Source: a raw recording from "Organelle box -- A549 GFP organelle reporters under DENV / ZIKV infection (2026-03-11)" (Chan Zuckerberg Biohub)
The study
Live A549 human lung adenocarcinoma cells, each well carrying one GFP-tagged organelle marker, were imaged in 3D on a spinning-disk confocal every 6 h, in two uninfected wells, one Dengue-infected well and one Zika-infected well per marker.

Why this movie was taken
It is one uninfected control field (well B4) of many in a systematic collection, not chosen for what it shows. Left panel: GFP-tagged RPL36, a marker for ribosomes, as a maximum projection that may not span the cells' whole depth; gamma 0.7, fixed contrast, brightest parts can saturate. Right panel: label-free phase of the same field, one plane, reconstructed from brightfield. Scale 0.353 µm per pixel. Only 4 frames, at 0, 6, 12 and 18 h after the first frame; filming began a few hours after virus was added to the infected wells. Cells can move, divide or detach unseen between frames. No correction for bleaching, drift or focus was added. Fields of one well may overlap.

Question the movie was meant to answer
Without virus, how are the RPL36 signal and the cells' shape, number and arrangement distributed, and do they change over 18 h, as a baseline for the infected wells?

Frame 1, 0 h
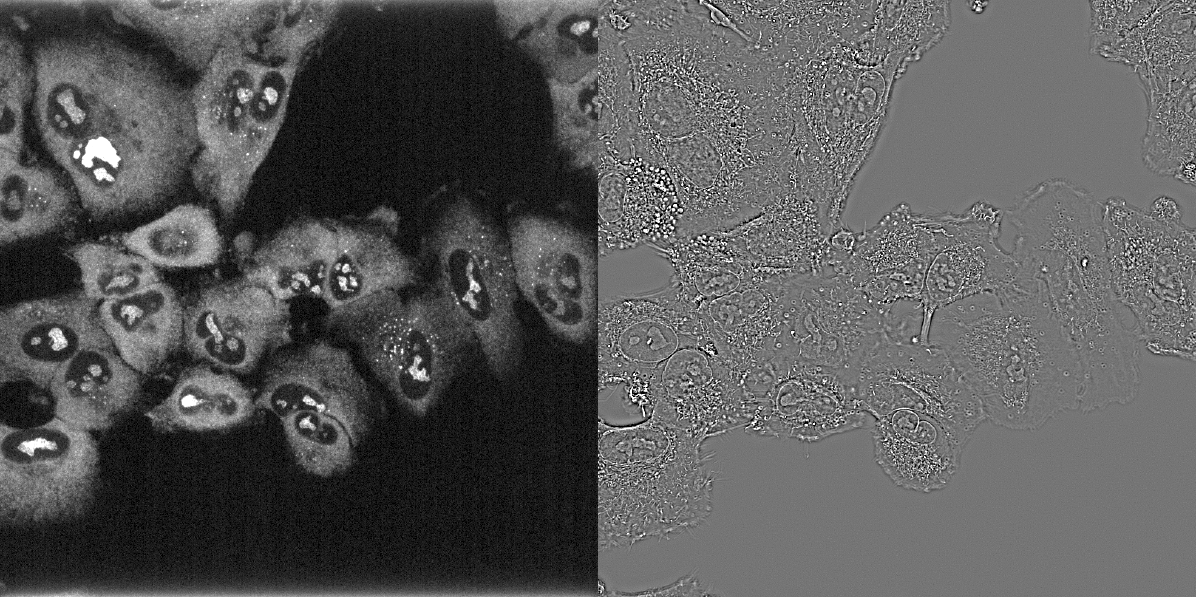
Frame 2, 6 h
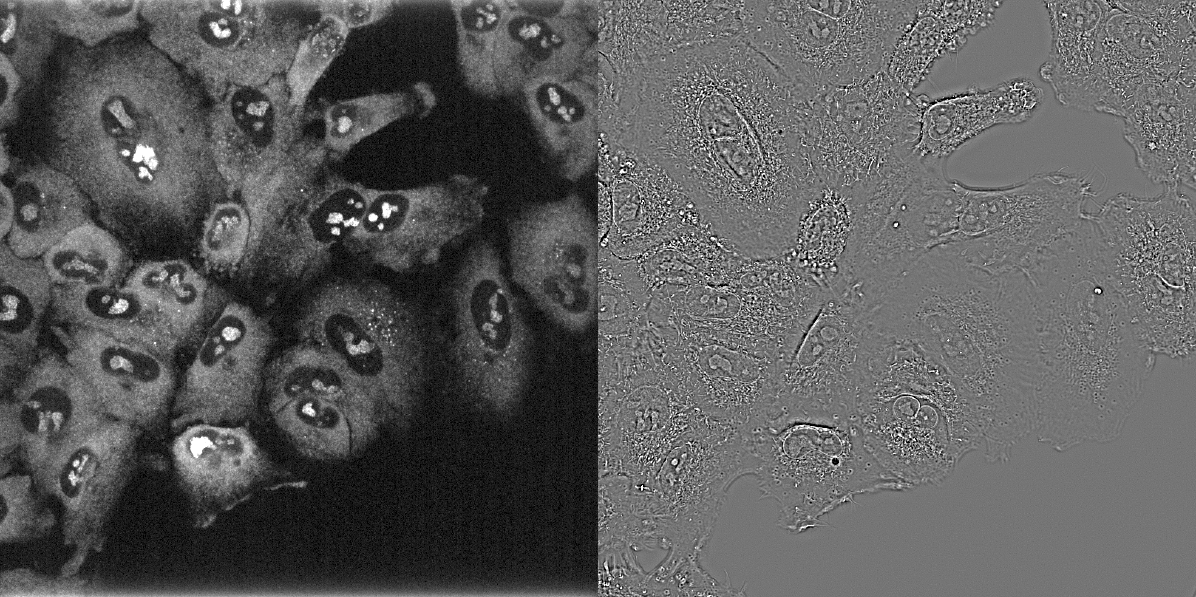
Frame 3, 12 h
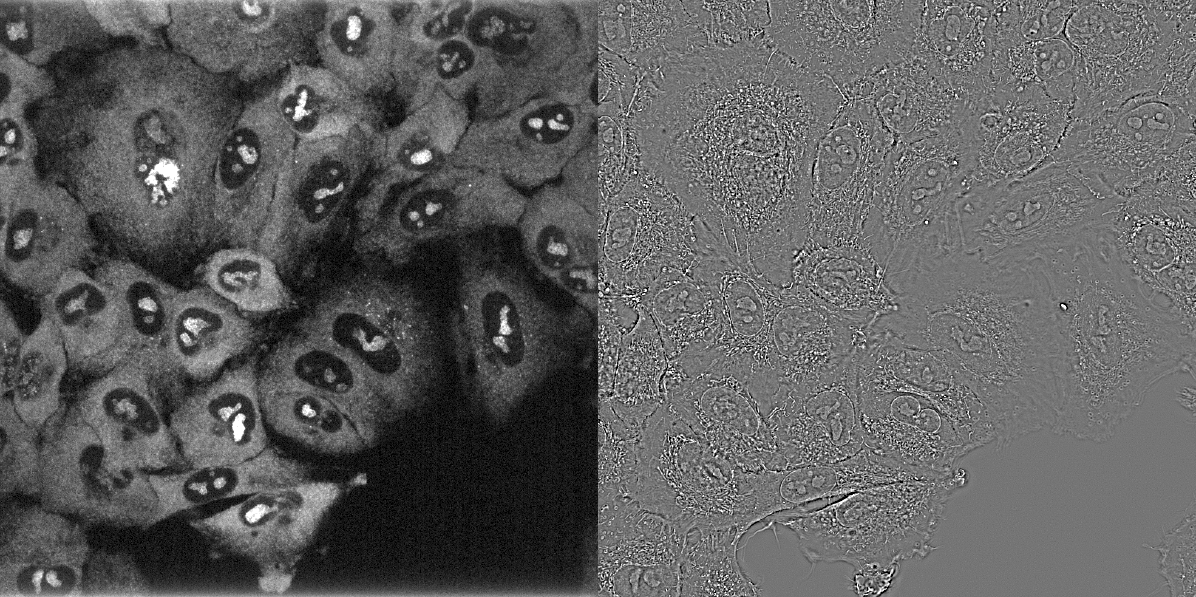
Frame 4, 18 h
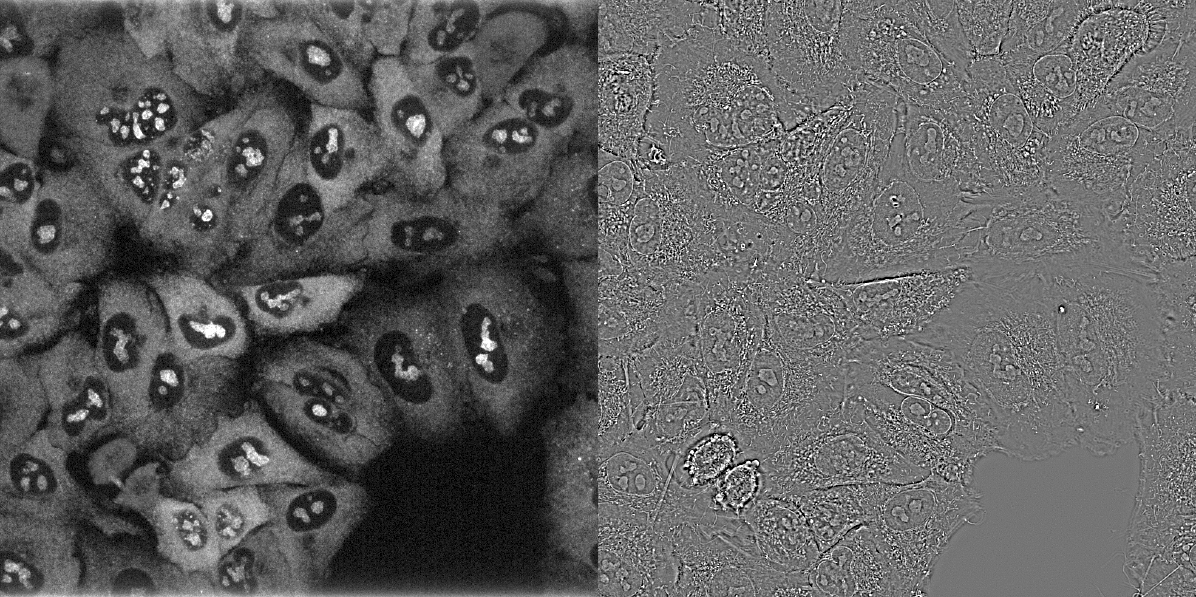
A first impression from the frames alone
A stable binucleate cell is replaced by several unequal nuclei with many small, similarly bright nucleoli. Frames: from 0 to 12 h the cell keeps two nuclei with a border between them. At 18 h at least two large nuclei and some smaller ones, all with many small round nucleoli, occupy its place. Established: nucleoli disassemble in mitosis and re-form from many small bodies. Inference: an abnormal, perhaps multipolar, mitosis with failed or partial cytokinesis is likely, because the old dim-versus-saturated contrast is gone, as if the nuclear contents had mixed. Nuclear fragmentation without mitosis, or arrival of neighbouring cells, remains possible.

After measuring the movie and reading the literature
Two-nucleus cell becomes cluster of unequal nuclei
In an uninfected lung cancer culture, one large cell with two very different nuclei (1 of 1 such cell in this film) was replaced between 12 and 18 hours by two large and about five small nuclei, perhaps by a faulty cell division, but no frame caught a division happening.

What cannot be tested comes first: no frame shows this cell dividing, there is no DNA or membrane label, and the border measurement was inconclusive. The finding is one event in one cell; none of five other movies shows it.

What is seen is clear. A large flat cell in an uninfected A549 field keeps two touching nuclei in one cytoplasm at 0, 6 and 12 h. One has dim nucleoli (means 125-135) and one bright (192-222, with 37-66% of nucleolar pixels saturated). At 18 h a lobed nucleus of 386 µm², another of 187 µm² and five small bodies of 22-82 µm² occupy the site. Single-plane phase also shows several nuclear outlines, so projection or focus did not create the change in number, though overlap in the projection could make the largest look like one nucleus. Neighbours can be matched by eye and no displaced binucleate is visible.

Two parts of the first reading are narrowed. Many nucleoli are shown for one nucleus only: 9-11 parts, the highest of 290 detected objects by a crude detector; the second has 3-5. And the loss of the dim/bright contrast is partly shared by the field. Outside this cell, saturated pixels fell from 505 to 230 and nine matched neighbours dimmed to a median ratio of 0.79; this cell's own saturated patch had already varied from 530 to 151 to 240 px. The absence of any well-focused dim nucleus at 18 h is less easily explained, but the dim nucleus was defocused at 12 h, and body D remains dim.

The best inference is an unfilmed aberrant mitosis with missegregation, about 70%; multipolar, about 45%. Fragmentation without division gets about 15%, and contributed or overlapping neighbours about 10%. Which nuclei share a cell is unresolved. One binucleate in uninfected1_7 stayed binucleate for 18 h, and a cell there divided normally, but its signal was too bright to serve as a nucleolar control. Multilobed nuclei exist in another uninfected field at 0 h, so abnormal nuclei need no virus.

The nearest known work shows treated binucleate cells entering multipolar mitosis, and daughters re-fusing into a multinucleated cell (PMC4891019). Multipolar divisions are common but line-dependent in induced binucleates, 29-90% (PMC3208627), and occur spontaneously in MCF10A (PMC13325660). The record says nothing on this. What remains new is one untreated A549 example with a ribosome marker: a real event, ordinary in kind, useful as a baseline caution.

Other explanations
1. Nuclear fragmentation or amitosis without mitosis: about 15%. FOR: small bodies, granular D. AGAINST: cell flat, A and B exclude cytoplasmic signal sharply (nucleoplasm/cytoplasm 0.30, 0.29); does not by itself explain A at 386 µm².
2. Bipolar mitosis with lagging chromosomes giving micronuclei: about 25%, inside the 70%. Not separable from multipolar here.
3. Immigrant or overlapping cells contributing some nuclei, especially C-F beside the adjacent cell: about 10%. AGAINST: neighbours matched by eye, none missing. Ownership of C-F is unresolved.
4. Earlier hidden micronuclei plus nucleolar change: below 5%.
5. Focus, projection, saturation: below 3% for the change in nuclear number, because single-plane phase independently shows several outlines with nucleoli at 18 h; but substantial for the brightness part.

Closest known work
NEAREST: PMC4891019 (opened passages): asbestos-treated LC-HK2 cells; binucleate or multinucleate cells enter multipolar mitosis, and daughters can re-fuse into one multinucleated cell. Same: sequence proposed here. Differs: treated, another line, dense time-lapse that actually shows mitosis.
PMC3208627 (opened passages): 86-91% of cytochalasin-induced binucleate cancer cells entered mitosis; multipolar in 29% (HCT116), 68% (H1299), 90% (HeLa). Low HCT116 figure with normal p53 is relevant: A549 is generally regarded as p53 wild-type (established knowledge, not checked here), which argues for lower confidence in multipolarity.
PMC5355243 (opened passages): binucleates giving aneuploid daughters by multipolar or bipolar division; incomplete multipolar mitosis giving binucleates.
PMC13325660 (opened passages): spontaneous tripolar mitosis at about 1-2% in MCF10A with cytokinesis failure.
PMC6721694 (opened passages): heat-made polyploids from cytokinesis failure or fusion favour multipolar division.
PMC6199859 (opened passages): polynucleate A549 giants after staurosporine, significant fraction in treated but not untreated cultures.
PMC9957731 (abstract opening only), PMC6879204 and PMC8613291 (abstract openings only).
LEFT AS NEW: one untreated A549 example with a ribosomal-protein marker. No new mechanism.

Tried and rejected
Automatic segmentation: misses many nuclei and merged the target pair; rough ranking only.
Local-maxima counts: over-count, up to 18 in one saturated nucleolus; not used.
Automatic nucleolar area of the dim nucleus at 12 h (1 µm²): threshold failure.
Border profiles: inconclusive.
Integrated nuclear RPL36: 342,000 clipped units at 12 h, about 450,000 at 18 h; not interpretable because of saturation.
Whole-frame median as dimming control (65 to 57): dominated by cytoplasm and missed the nucleolar dimming; replaced by matched neighbours.
Filmed-division control: the one bracketed division is too bright to show nucleoli. Candidate sister pairs with several round nucleoli were not seen dividing.
Pair in main near (320,400) considered as a stable binucleate: a border line appears between the nuclei, so not counted.
No A549 passage found in PMC11287020.

